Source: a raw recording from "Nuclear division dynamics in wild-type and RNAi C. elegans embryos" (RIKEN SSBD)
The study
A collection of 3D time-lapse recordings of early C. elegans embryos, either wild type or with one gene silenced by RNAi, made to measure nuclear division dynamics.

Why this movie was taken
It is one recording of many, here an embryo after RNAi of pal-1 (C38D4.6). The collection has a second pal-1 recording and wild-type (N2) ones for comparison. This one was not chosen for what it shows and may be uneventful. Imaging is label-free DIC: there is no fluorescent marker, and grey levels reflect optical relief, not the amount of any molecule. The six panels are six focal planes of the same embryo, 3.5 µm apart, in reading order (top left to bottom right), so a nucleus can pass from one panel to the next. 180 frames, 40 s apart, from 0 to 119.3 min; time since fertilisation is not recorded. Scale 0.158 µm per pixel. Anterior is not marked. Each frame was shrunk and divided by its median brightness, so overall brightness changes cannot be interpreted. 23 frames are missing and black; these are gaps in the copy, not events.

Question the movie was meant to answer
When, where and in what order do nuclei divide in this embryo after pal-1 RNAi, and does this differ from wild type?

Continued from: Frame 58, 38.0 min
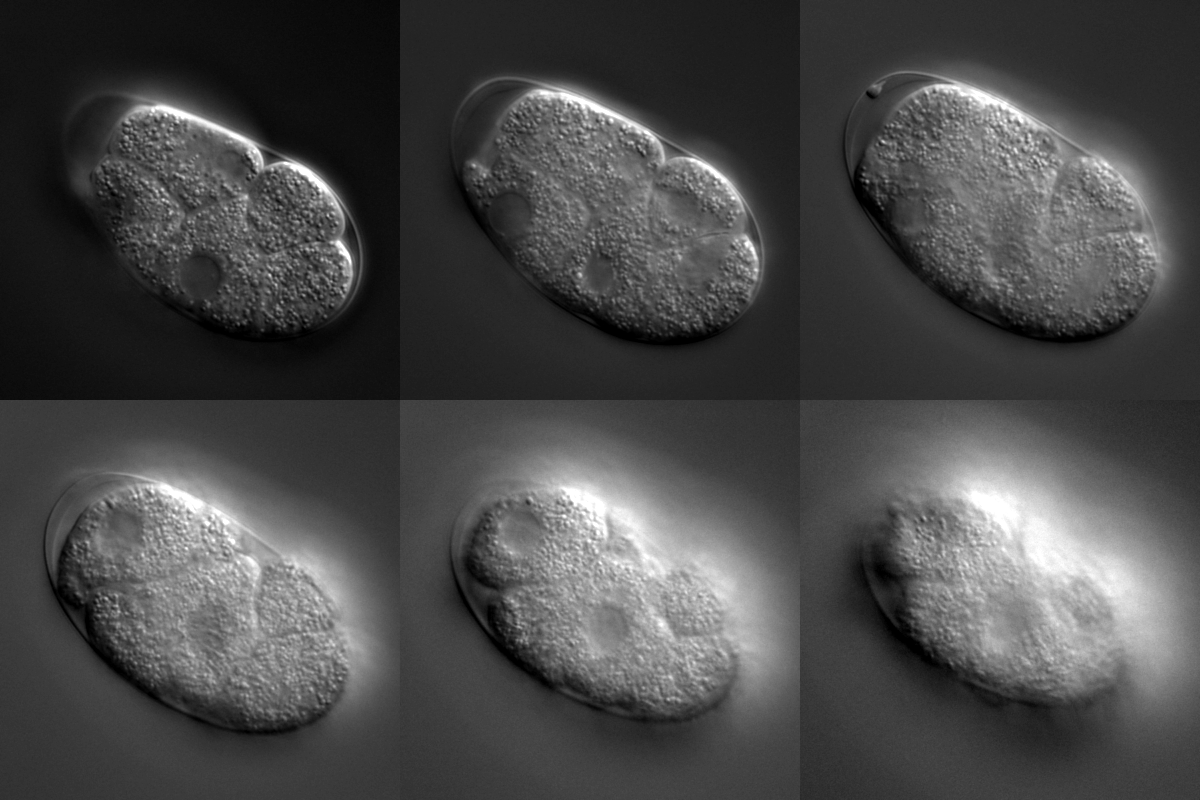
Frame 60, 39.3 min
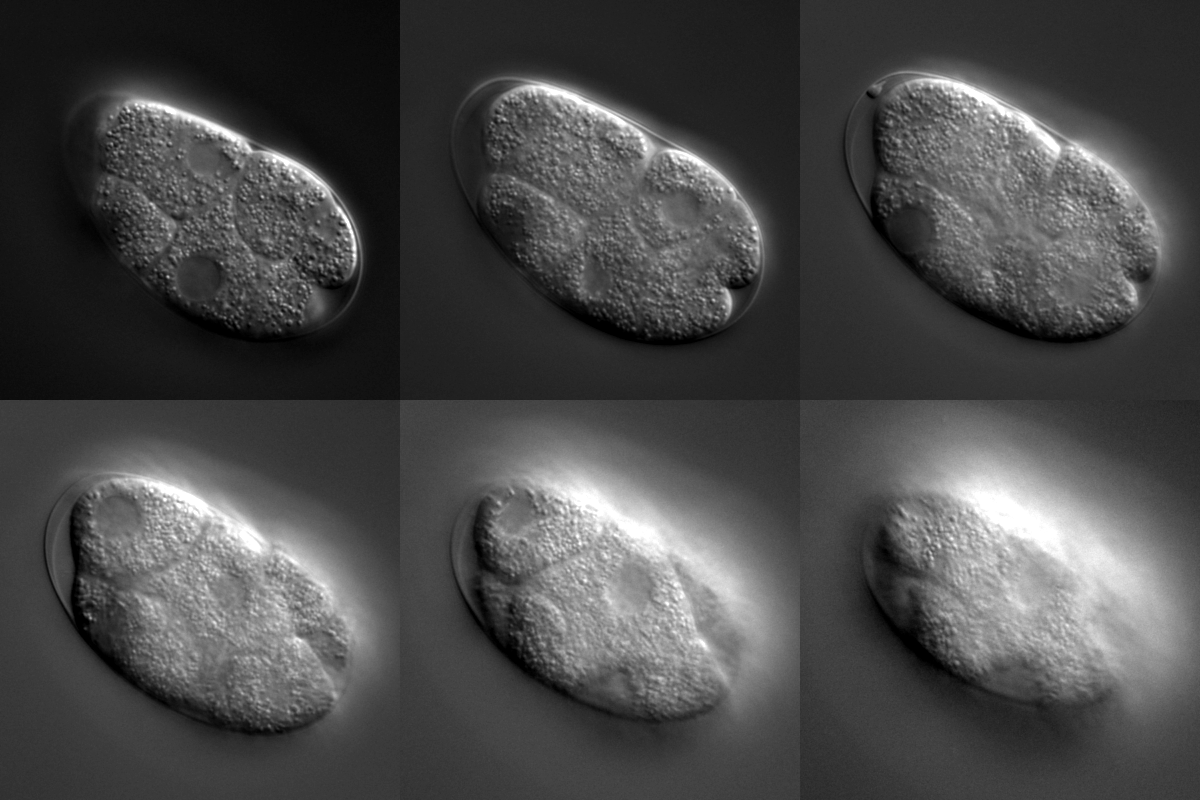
P2 is now in cytokinesis, splitting into two unequal posterior cells. Its diffuse mitotic clearing of 38.0 min has given way to a new notch at the posterior pole, cutting in through several planes. The notch separates a smaller lobe on the ventral, shallow side from a larger rounded part lying deeper and dorsal, where a second clear area has appeared. The small lobe keeps P2's old contact with E, so it is probably the germline cell P3, and the deeper part C; wild-type P2 also sets C dorsally and leaves P3 beside E. P2 trails EMS by about 3 min, a normal lag, and C's fate cannot yet be judged. The sharp disc just in front of this contact is E's re-formed nucleus; MS's is visible too, so both EMS daughters are back in interphase.

The AB granddaughters also remain in interphase, but the deep ABp daughter is on the move. Its nucleus has shifted ventrally by roughly 7 µm since 38.0 min, its cell now reaches the ventral edge in the deep planes, and an oblique contact with the deep ABa daughter has become clear. In wild type the left daughter, ABpl, moves ventrally at this time, with its movement tied to EMS cytokinesis (PMC6776615), so this is probably ABpl and the deep side the left. A slight turn of the whole embryo could add to the shift.

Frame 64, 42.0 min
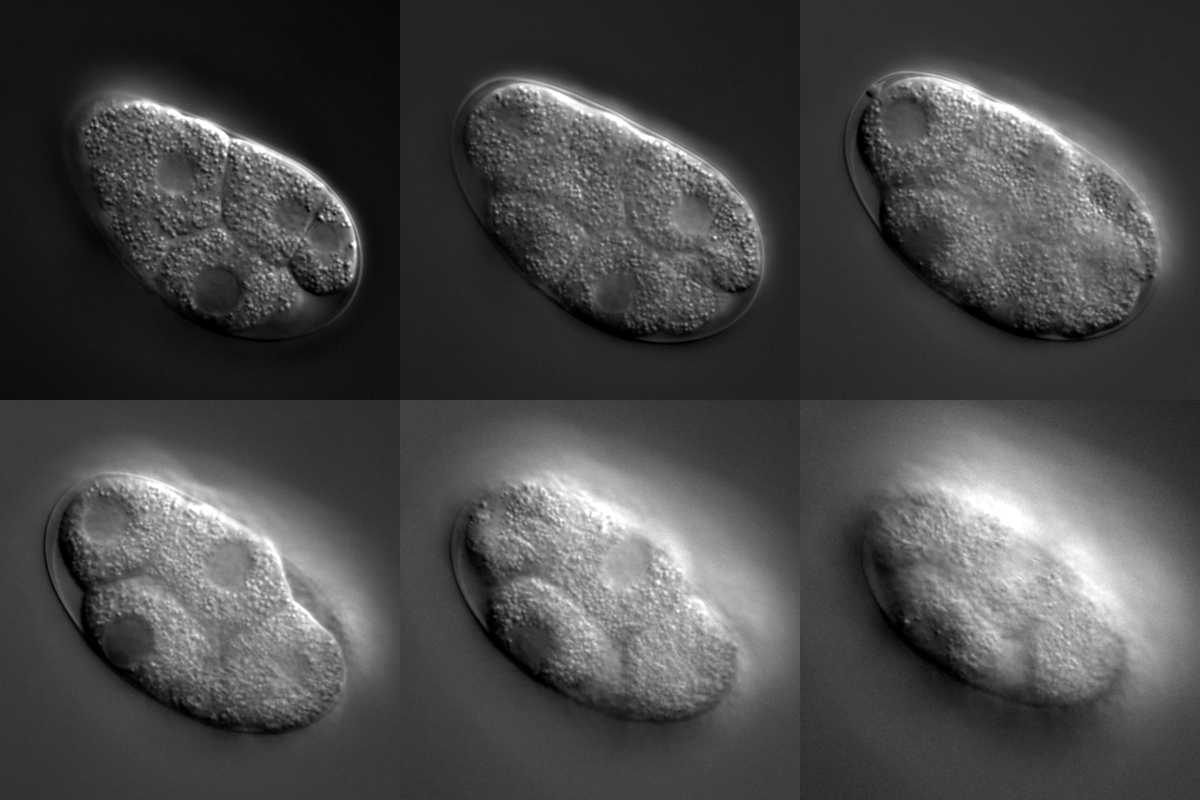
P2 has completed its unequal division, giving an eight-cell embryo. By 40.7 min C has a clear nucleus in the deeper planes of the large dorsal-posterior cell, and by 42.0 min P3 has a smaller one in the compact cell on the shallow, ventral side of the posterior pole. The thin straight boundary that sharpens beside P3 separates it from E, whose nucleus lies just in front; it is the old P2–E contact, now inherited by P3. PAL-1 would normally now act in C, so correct placement says nothing yet about its fate.

The eight cells have meanwhile rearranged in one rotational sense. The nucleus of the deep ABp daughter, probably ABpl, has moved about 11 µm ventrally since 38.0 min, while MS's has slid about 5 µm away from the ventral edge over the shallow face. Anteriorly, the ventral ABa daughter rises by more than one plane as the dorsal one sinks. E and the shallow ABp daughter hardly move, by less than 2 µm, so the embryo is not simply rolling as a rigid body. This resembles wild-type chiral morphogenesis, in which ABpl moves ventrally and the midline tilts (PMC6776615); cortical contractility drives it there and probably here. The ventral midline now faces partly toward the shallow side.

The AB-derived nuclei remain intact, so their next mitosis has not begun.

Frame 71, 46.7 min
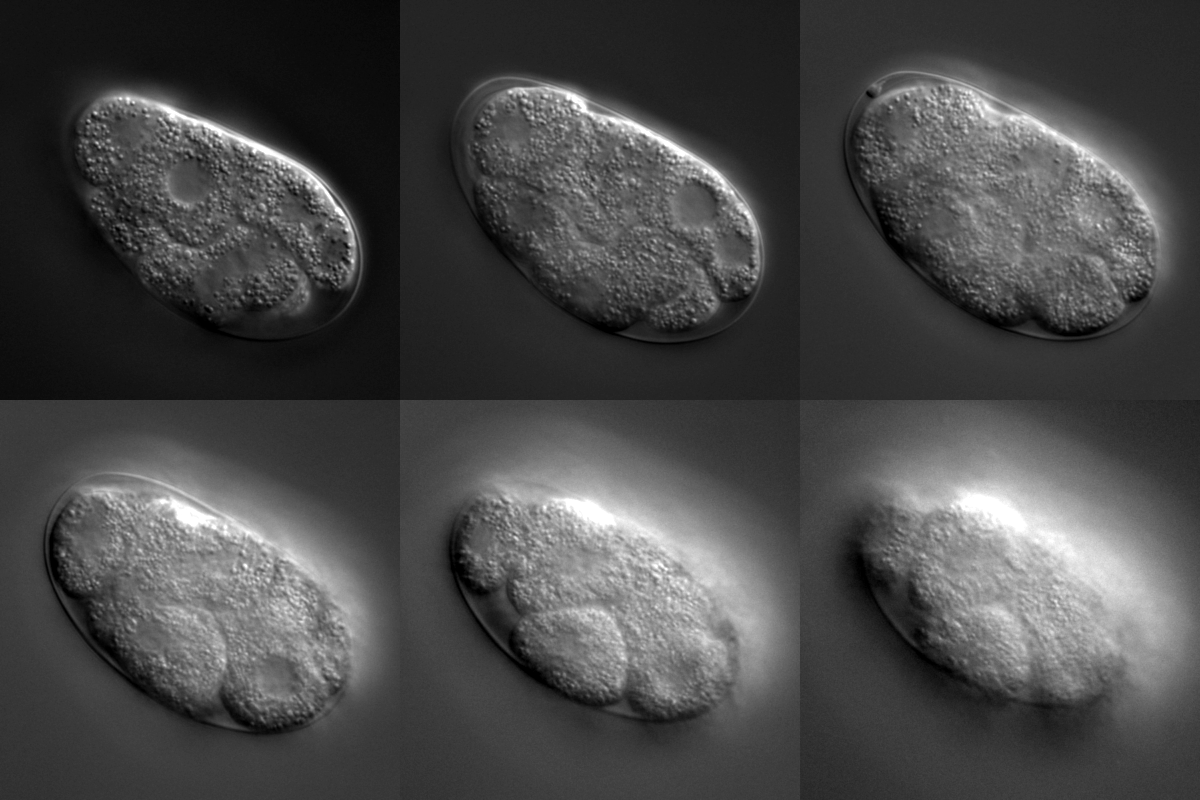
The four AB granddaughters have entered mitosis nearly together, while the four descendants of P1 stay in interphase. Four nuclei still had outlines at 43.3 min: the anterior one (probably ABal), the deep anterior-dorsal one (ABar), the deep one that moved ventrally (ABpl) and the shallow dorsal one (ABpr). By 45.3 min all were irregular or faint, so envelope breakdown came roughly between those times, about 15 min after ABa and ABp. By 46.7 min stretched clear zones in ABpr and ABpl suggest anaphase spindles. The deep anterior-dorsal cell has rounded and clefts have opened around it, consistent with mitotic cortical tension. No division is clearly complete.

Intact nuclei remain in the shallow central cell, MS; in E behind it; in the compact P3 at the posterior pole; and in the deep posterior cell, C. Their staying in interphase while all the others enter mitosis together supports these assignments.

The AB-first order is as in wild type; C's timing remains untested.

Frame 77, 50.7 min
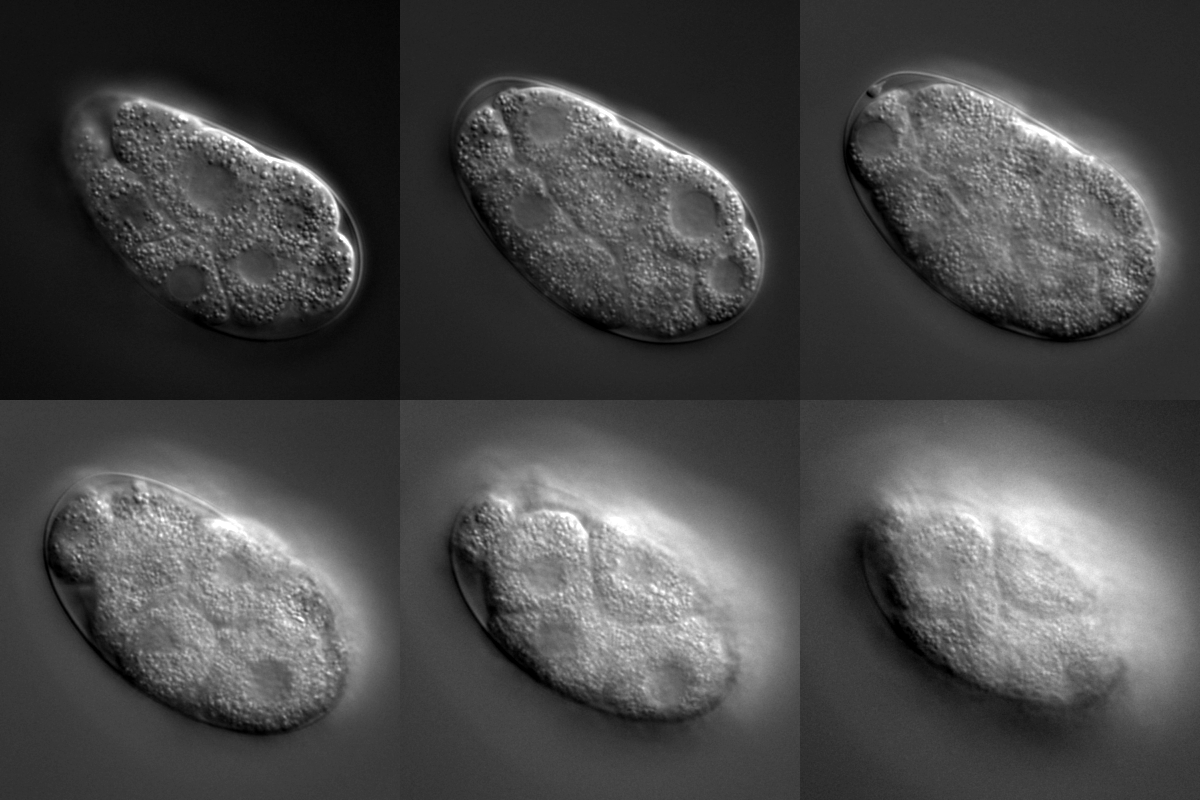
The four AB granddaughters have divided nearly together, taking the embryo to about 12 cells: eight AB descendants plus MS, E, C and P3. The deep ventral cell, probably ABpl, notched at the eggshell by 47.3 min, and a boundary and nucleus were visible by 48.7 min; a cleft now marks the border between its daughters. The shallow dorsal cell, probably ABpr, formed two nuclei by 48.7 min, with a boundary between them clear by about 50 min. New nuclei and borders also appear anteriorly, though sister pairing across depth is uncertain. The new cells have relaxed and spread, filling the dorsal-posterior gap, as expected when mitotic cortical tension falls.

The nuclei of MS in the centre, E behind it, C deep in the posterior and P3 persisted throughout, strengthening their assignment to the slower P1 lineage. MS's nucleus has enlarged and its edge looks softer, perhaps approaching envelope breakdown. In wild type, MS and E divide next, then C, so C's delay after them is the first useful test of pal-1 timing; the order so far is normal.

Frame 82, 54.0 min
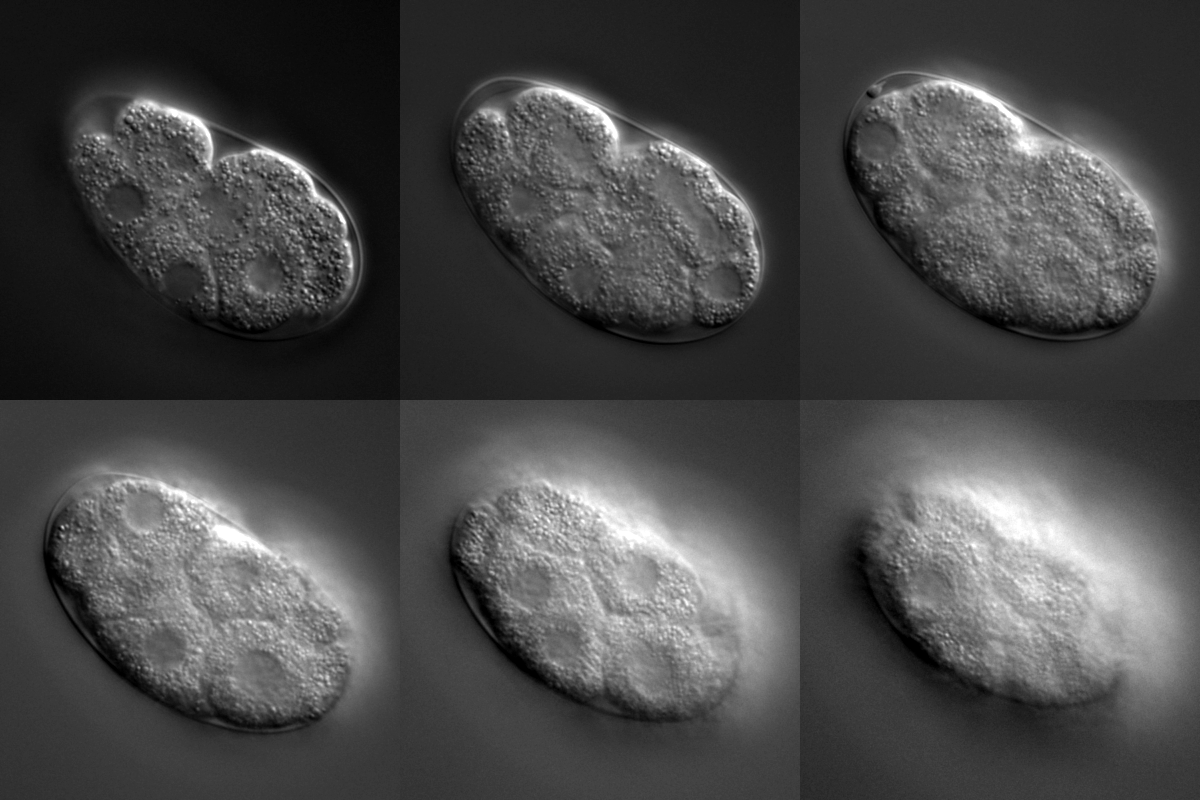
MS and E, the two EMS daughters, have entered mitosis one after the other, while C and P3 remain in interphase. The MS nucleus distorted and lost its outline by about 52.0 min. E's large nucleus stayed round until about 52.7 min, then gave way to an elongated clear zone, probably its spindle, by 54.0 min. MS also has separate clear zones, suggesting anaphase. A cleft that appeared on the ventral surface by 52.7 min has deepened beside MS; it could be the MS–E contact opening as both cells round, or MS's furrow, so neither division is proven complete.

The newly divided AB cells have distinct interphase nuclei. The deep posterior nucleus, C's, has swollen, probably by continued import, but remains intact. MS, then E, before C matches wild type; C's lag is still open.

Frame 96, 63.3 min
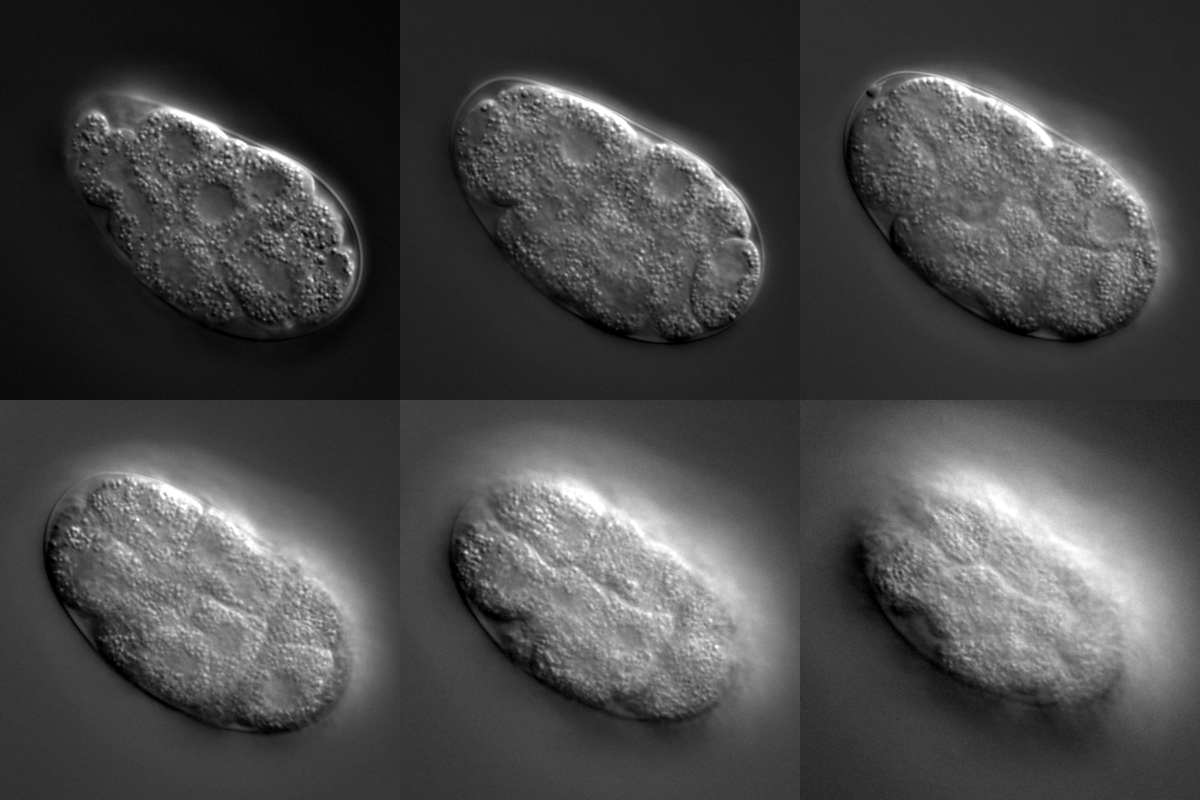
MS, E and then C have divided, giving about 15 cells before the AB descendants began their next mitosis. By 57.3 min, two nuclei had re-formed on each side of the old ventral cleft, which had largely closed as the cells spread. That cleft was therefore probably the MS–E contact, not MS's furrow.

C's deep nucleus blurred at about 55.3 min and was gone by 57.3 min. A furrow indented the posterior edge, and by 58.7 min it had cut out a rounded daughter. C thus entered mitosis about 2–4 min after E, close to wild type. This suggests no gross timing defect, though PAL-1's role in C fate could show in later divisions.

The eight AB cells still had clear nuclei at 60.0 min. By 63.3 min most had lost their outlines, leaving irregular or stretched clear zones, about 16–18 min after the previous AB entry. The MS and E daughters keep intact nuclei. P3 has become a distinct oval with an elongated clear centre, possibly early mitosis.

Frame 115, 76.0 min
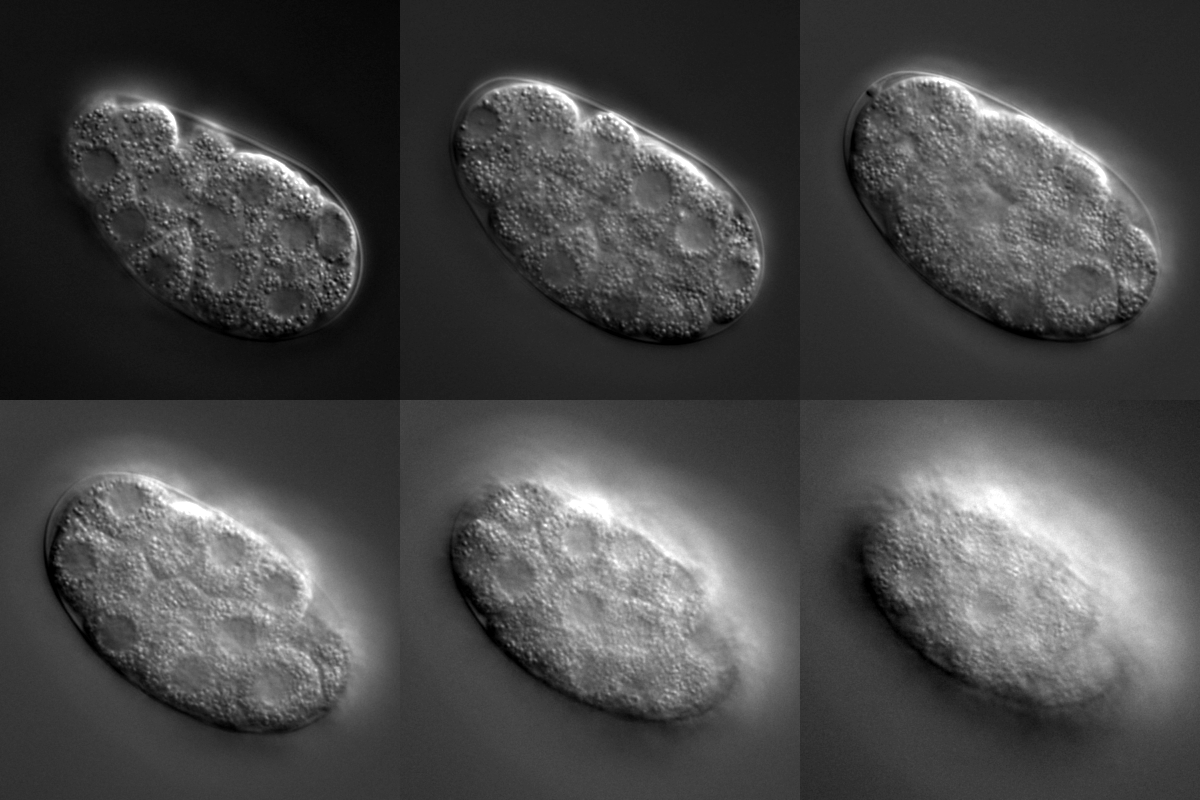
The eight AB cells have completed their near-synchronous mitosis, taking the embryo to roughly 24 cells, and the two MS daughters now appear to be following. Small AB nuclear discs re-form from about 65 min and are distinct across several planes by 69.3 min. The exact count is uncertain because sister pairs overlap in depth.

P3 probably divided at about 65 min: its oval outline gives way to posterior cells with nuclei in adjacent planes, probably D and the germline precursor P4. This supports the earlier mitotic reading.

The central MS-lineage nuclei stay clear until 72.0 min, then fade by 74–76 min, about 21 min after MS itself. Deepening ventral clefts isolate rounded cells, consistent with mitotic tension, but no division is proven complete. Two large nuclei behind them, probably Ea and Ep, remain intact. In wild type E daughters gain a gap phase and then ingress; I see no clear ingression yet.

At least one large deep posterior nucleus, probably a C daughter, remains intact about 19 min after C's breakdown. Its division is the next test of PAL-1 loss.

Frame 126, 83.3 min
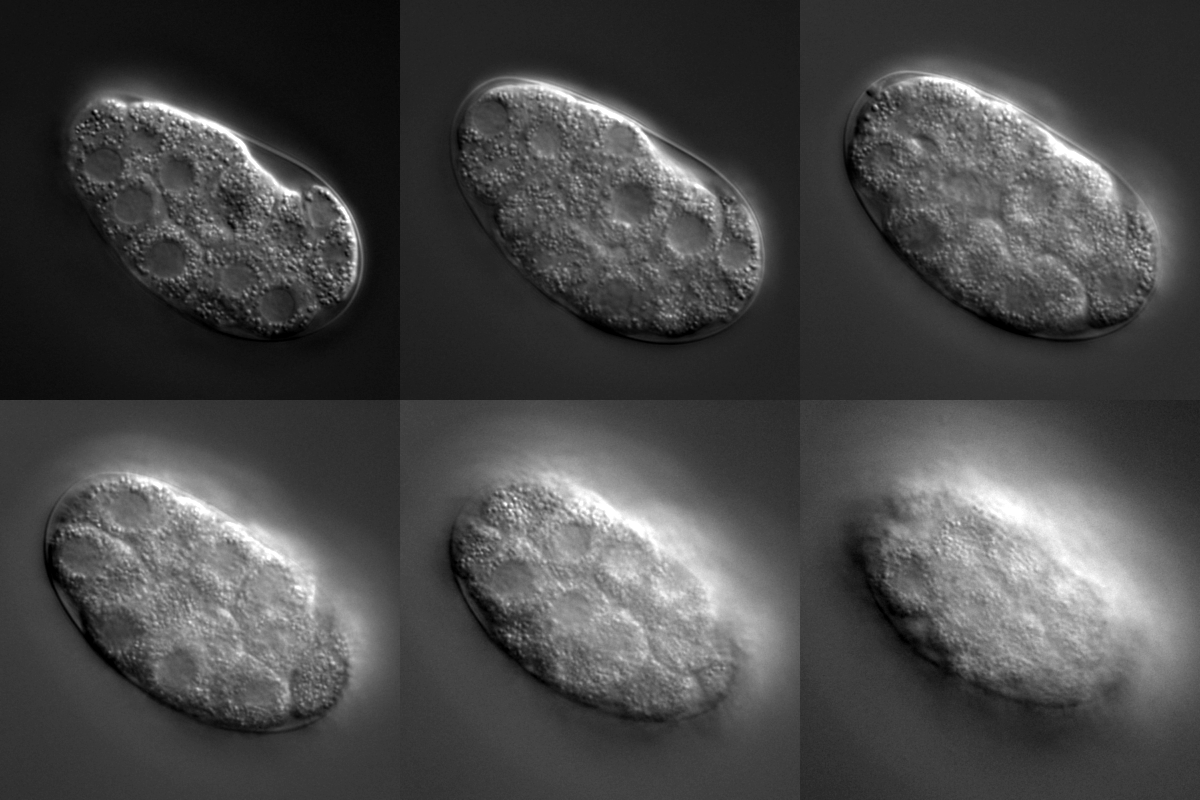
The two E daughters have probably begun to ingress, starting gastrulation. Their large interphase nuclei stay intact, but the anterior one moves inward from the ventral surface and the other fades from the shallowest plane while staying sharp in the next. The surface over them has pulled away from the eggshell, and from about 80 min a notch deepens beside a posterior cell, probably P4. In wild type, apical actomyosin contraction draws Ea and Ep inward; here the force is inferred.

The MS daughters have probably divided: the earlier ventral clefts closed by 80 min as those cells relaxed, and new nuclei then appeared near the surface.

The C daughters have followed. The large deep posterior nucleus, probably one of theirs, was still a disc at 78.0 min, elongated by 79.3 and replaced by a spindle-like clearing at 80.0–80.7, about 22–24 min after C's own breakdown; a second deep nucleus, probably its sister's, fades at the same time. By 82.0–83.3 min rounded cells with diffuse clear centres occupy this deep posterior region, probably the new C granddaughters. MS daughters before C daughters matches wild type, so no gross pal-1 delay is apparent, though fate remains untested.

Most AB nuclei, shallow and deep, are still intact, so the next AB round has not visibly started.

